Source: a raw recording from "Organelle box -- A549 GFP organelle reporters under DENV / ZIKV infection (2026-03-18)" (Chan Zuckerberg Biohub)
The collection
Live A549 human lung adenocarcinoma cells, each well carrying one of six GFP-tagged organelle markers, were imaged in 3D every 6 h on a spinning-disk confocal under four conditions: two uninfected replicate wells, Dengue virus and Zika virus. For this marker there are 16 uninfected fields (wells A5, B5), 9 Dengue and 8 Zika fields.

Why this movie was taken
It is one uninfected control field, for comparison with the infected wells; it was not chosen for any event. Left: GFP-tagged ATP1B3, a plasma membrane marker, as a maximum projection that may not span the cells' whole depth (gamma 0.7; brightest parts can saturate). Right: label-free phase, one plane, reconstructed from brightfield. No channel reports infection, and the predicted nucleus and membrane channels are not shown. Four frames, at 0, 6, 12 and 18 h after the first; 0.353 µm per pixel. No virus was added to this well. Cells can move, divide or detach unseen between frames. Bleaching, drift and focus are uncorrected. Fields of one well may overlap and are not independent replicates.

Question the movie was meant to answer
Without virus, do the number, shape and arrangement of the cells and the level and distribution of the ATP1B3 signal change over 18 h, and if so how?

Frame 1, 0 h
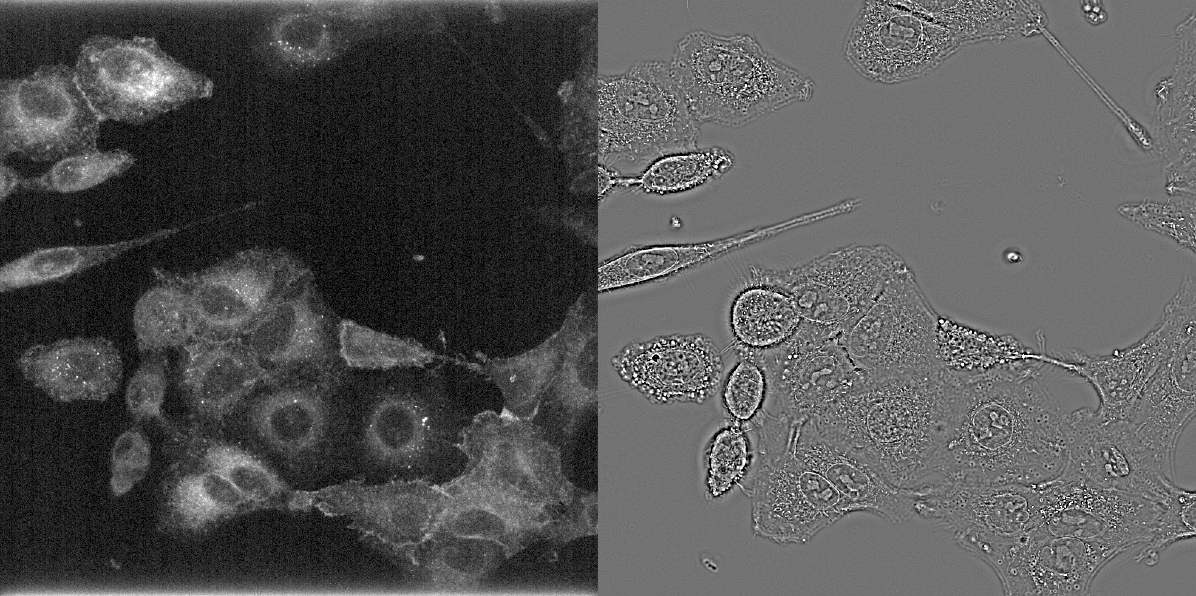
These are A549 cells, a human lung adenocarcinoma line descended from alveolar epithelium, growing without virus. The tagged protein, ATP1B3, is the β3 subunit of the Na,K-ATPase. From other work, β subunits pair with the catalytic α subunit in the endoplasmic reticulum, and only the assembled pair leaves for the Golgi and plasma membrane (PMC8192048), where the pump exports three Na⁺ for every two K⁺ imported, sustaining the gradients behind cell volume and membrane potential. The marker therefore reports the surface pool plus protein being made, trafficked or recycled.

At the start the population is subconfluent, covering a little over half the field, with cells free to spread, migrate or divide. Many cells have joined into a thin, spread island, while others sit apart. A spindle-shaped cell extends a process of about 65 µm, and a cell of the upper group has another of nearly 60 µm, whose swollen tip stops just short of the cells opposite. Division is probably under way at the island's edge: one spherical cell shows no dark nucleus in the ATP1B3 signal, as expected once the nuclear envelope breaks down, and two small oval cells with nuclei are joined end to end, perhaps daughters. Loose attachment could also round them. One spread cell or closely joined pair at the lower margin holds two adjacent nuclei, suggesting recent division or binucleation.

ATP1B3 outlines some cell contacts and ruffled edges, but much signal surrounds nuclei, with rims probably marking ER and nuclear envelope, and scattered puncta probably endosomes or lysosomes. Levels vary between cells.

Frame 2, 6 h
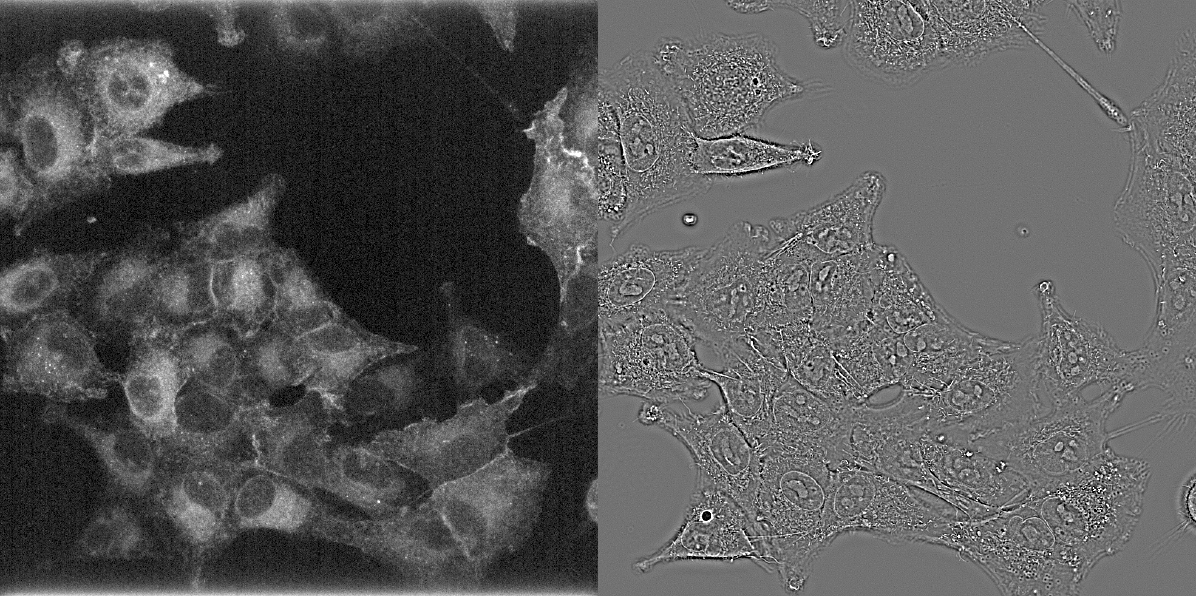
The uninfected cells have spread and packed into a larger, more crowded island, and cells now cover about two thirds of the field. The compact cells on its edge are gone as such, and flattened cells with clear nuclei occupy that region. They probably spread or divided and then respread, though a 6 h gap hides individual fates. Nuclei in the field rise from about 28 to 35, roughly a quarter. A549 cells divide about every 21 h (PMC4964947), so division alone would add about a fifth in this time and could account for most of the rise; the island gained more than that, so neighbours probably joined it. The isolated spindle-shaped cell is no longer recognisable and may have shortened its process and joined. Edge cells still push blunt protrusions into open space, and the group opposite has advanced roughly 15 µm into the gap, with ATP1B3 concentrated in its ruffled or folded margin.

The long process of the upper group keeps its length, but its base and swollen tip have both shifted about 10 µm, the tip back toward its own cell. That suits a tail dragged behind a moving cell, and its tip now reaches the advancing neighbour.

ATP1B3 draws sharper lines between several island cells, as expected where two pump-bearing membranes stand side by side. Perinuclear signal remains strong and uneven between cells, so this looks like new contact geometry more than a shift of the whole pool to the surface.

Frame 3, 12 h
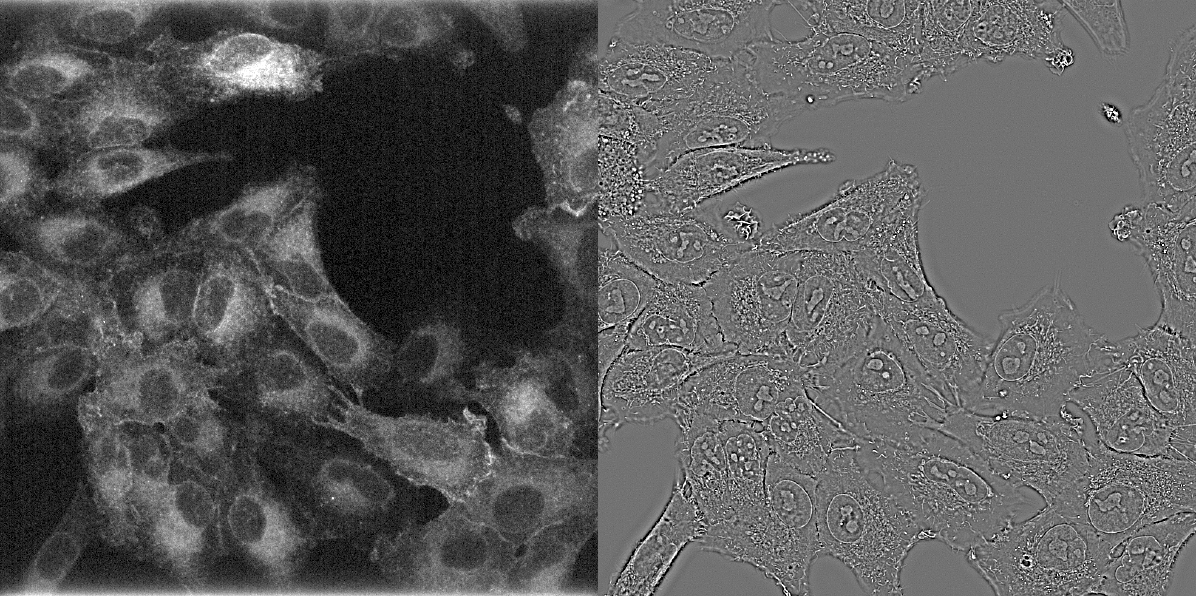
The uninfected cells are closing the open space by spreading and migrating: the upper group and the main island, largely separate at 6 h, now meet away from the open gap, and the island joins the group opposite more broadly. Cells cover nearly four fifths of the field. The island's apex has pushed about 10 µm into the remaining gap, whereas a tapered cell pointing into it has moved its tip only about 5 µm, so a pointed shape alone does not show active advance. Nuclei rise only slightly, to about 38. Two small adjacent nuclei low in the island could be recent daughters, but no mitosis is visible.

The long process that reached across the gap is gone. A small refractile body carrying ATP1B3 lies about 8 µm from its former tip, probably a fragment left by retraction. Similar granular bodies elsewhere are mostly knobs still attached to the ends of living cells; one lies apart on the island's edge and could be shed membrane or debris, but no cell is seen dying.

ATP1B3 marks uneven seams between neighbours and a ruffled cell end, while perinuclear signal, often a one-sided crescent, probably marks ER and Golgi cargo. One edge cell of the upper group is far brighter than its neighbours, and its signal fills a fine perinuclear mesh and rims the nucleus. That points to a large intracellular pool, from higher expression or slow export, more than to membrane folding. A single cell does not explain the whole field, where typical ATP1B3 signal over cells is about a fifth above the start.

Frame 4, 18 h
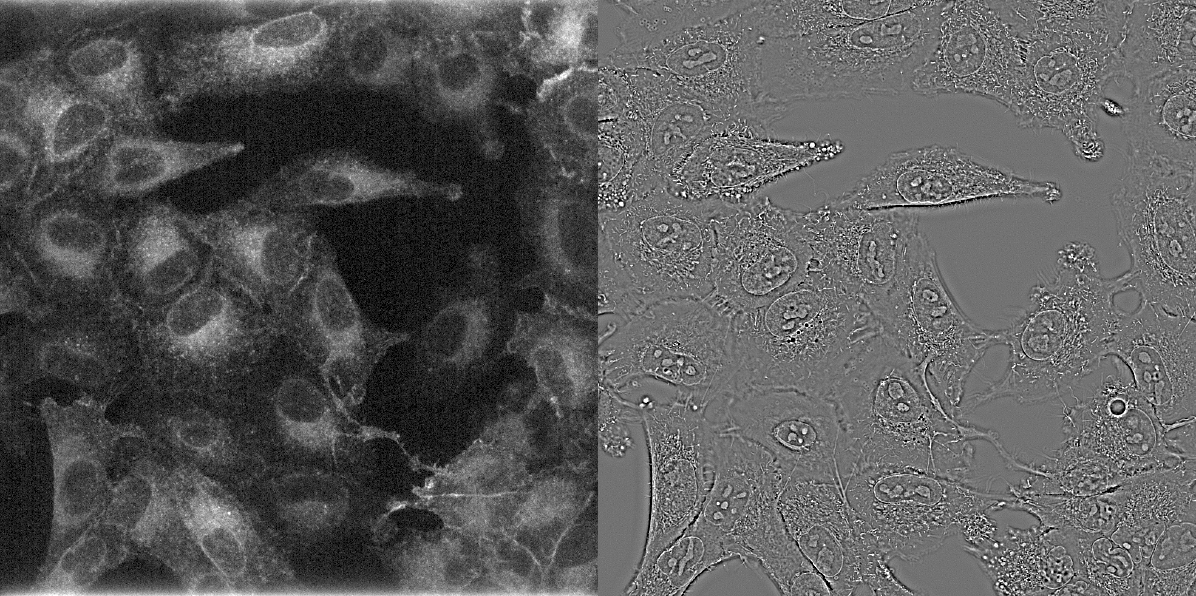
The uninfected cells keep rearranging rather than simply sealing the gap. Cells now cover close to nine tenths of the field. The upper group has spread sideways until it abuts the cells opposite, leaving a small hole beside the refractile fragment, and a spindle-shaped cell, probably from the island's apex, reaches into the opening with a knob-tipped process that ends about 20 µm short of the far side. Its tapered neighbour has again advanced only about 5 µm.

Elsewhere contact is loosening: the broad join between the island and the group opposite has thinned to narrow bridges with new openings between them. ATP1B3 marks these strands, consistent with membrane tethers or retraction fibres left as cells pull apart. In other work A549 cells have E-cadherin at their borders yet form only a leaky barrier (PMC5079558); whether weak adhesion let these contacts open is not tested here. The crowded lower island has also spread out. Nuclei stay near 38 with no visible mitosis, so the extra cover comes mainly from each cell occupying more area, roughly a tenth more.

No cell matches the brightest one at 12 h. A cell about 17 µm from its position, with similar nucleoli, is probably the same one: its ATP1B3 is still perinuclear but about 40% dimmer and spread over a broader cell. Flattening, export from the perinuclear pool or focus could each explain this. Perinuclear crescents persist, while fewer seams look sharp: bright fine structures occupy about a third less of the cell area than at 12 h, though a focus change could contribute. This uninfected baseline varies substantially with contact and shape.

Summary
These uninfected A549 cells carry tagged ATP1B3, the β3 subunit of the Na,K-ATPase. From other work, β subunits assemble with the catalytic α subunit in the ER and travel to the plasma membrane (PMC8192048), where the pump sustains the ion gradients behind cell volume and membrane potential. The movie reports where ATP1B3 is, not pump activity.

At 0 h, separate groups and compact cells, some probably dividing, surround much open space. By 6 h the cells form a larger, crowded island with more nuclei and sharper ATP1B3 seams, while the compact edge cells are no longer recognisable. By 12 h the upper group and the island have met through spreading and migration, and a long process across the gap has gone. At 18 h the cells have spread further, yet some contacts have thinned to ATP1B3-bearing strands. Division probably supplied much of the growth, though no unmistakable mitotic figure was caught, and cells may also have entered or left the field.

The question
Yes, this uninfected field changes substantially, and the movie answers the question partly. Nuclei number about 28, 35, 38 and 38, and cells cover about 56, 67, 78 and 87% of the field, so cover first grows with cell number and then through spreading. The total rise, about a third in 18 h, is less than a 21 h division cycle (PMC4964947) would give, so some cells probably left or divided slowly. Rounded or isolated cells give way to flatter, connected ones, and the gap narrows unevenly. Typical ATP1B3 signal over cells rises about a fifth by 12 h and returns near its start by 18 h; three other uninfected fields share no consistent trend, so with uncorrected bleaching and focus this is not firm evidence of a changed level. Locally, island seams sharpen at 6 h, one cell is exceptionally bright at 12 h, perinuclear crescents are prominent at 12 and 18 h, and fine bright structures thin out at 18 h. Six-hour gaps hide fates, and one field cannot represent the wells. Infected fields should be compared at matched density.

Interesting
1. A process nearly 60 µm long reaches across the gap at 0 and 6 h, touches or nearly touches a neighbour at 6 h, and is gone at 12 h, with a small ATP1B3-bearing body left near its tip. It shifts about 10 µm between 0 and 6 h without changing length, its tip moving back toward its own cell, which favours a trailing tail over a fixed intercellular conduit, although A549 cells can form tunnelling nanotubes (PMC10427768). Confidence is high for the process, moderate for a tail. Minute-scale imaging with actin, tubulin and a transferable dye would test this.

2. ATP1B3 often forms a one-sided perinuclear crescent. This could be Golgi or ER cargo, perhaps subunit awaiting an α partner, since unassembled subunits are held in the ER (PMC8192048), or slowed by the tag. Confidence is moderate. Golgi and ER markers, surface biotinylation and comparison with untagged protein would separate these; tracking would show whether crescents face the direction of migration.

3. The brightest cell, at 12 h, owes its signal to a perinuclear mesh and nuclear rim, and the probable same cell is about 40% dimmer and broader at 18 h. The intracellular pool and cell thickness may therefore dominate cell-to-cell brightness, while bright ruffles and strands are local and may reflect folded or stacked membrane. Confidence is moderate. Full 3D stacks with ER and independent membrane markers would test it.

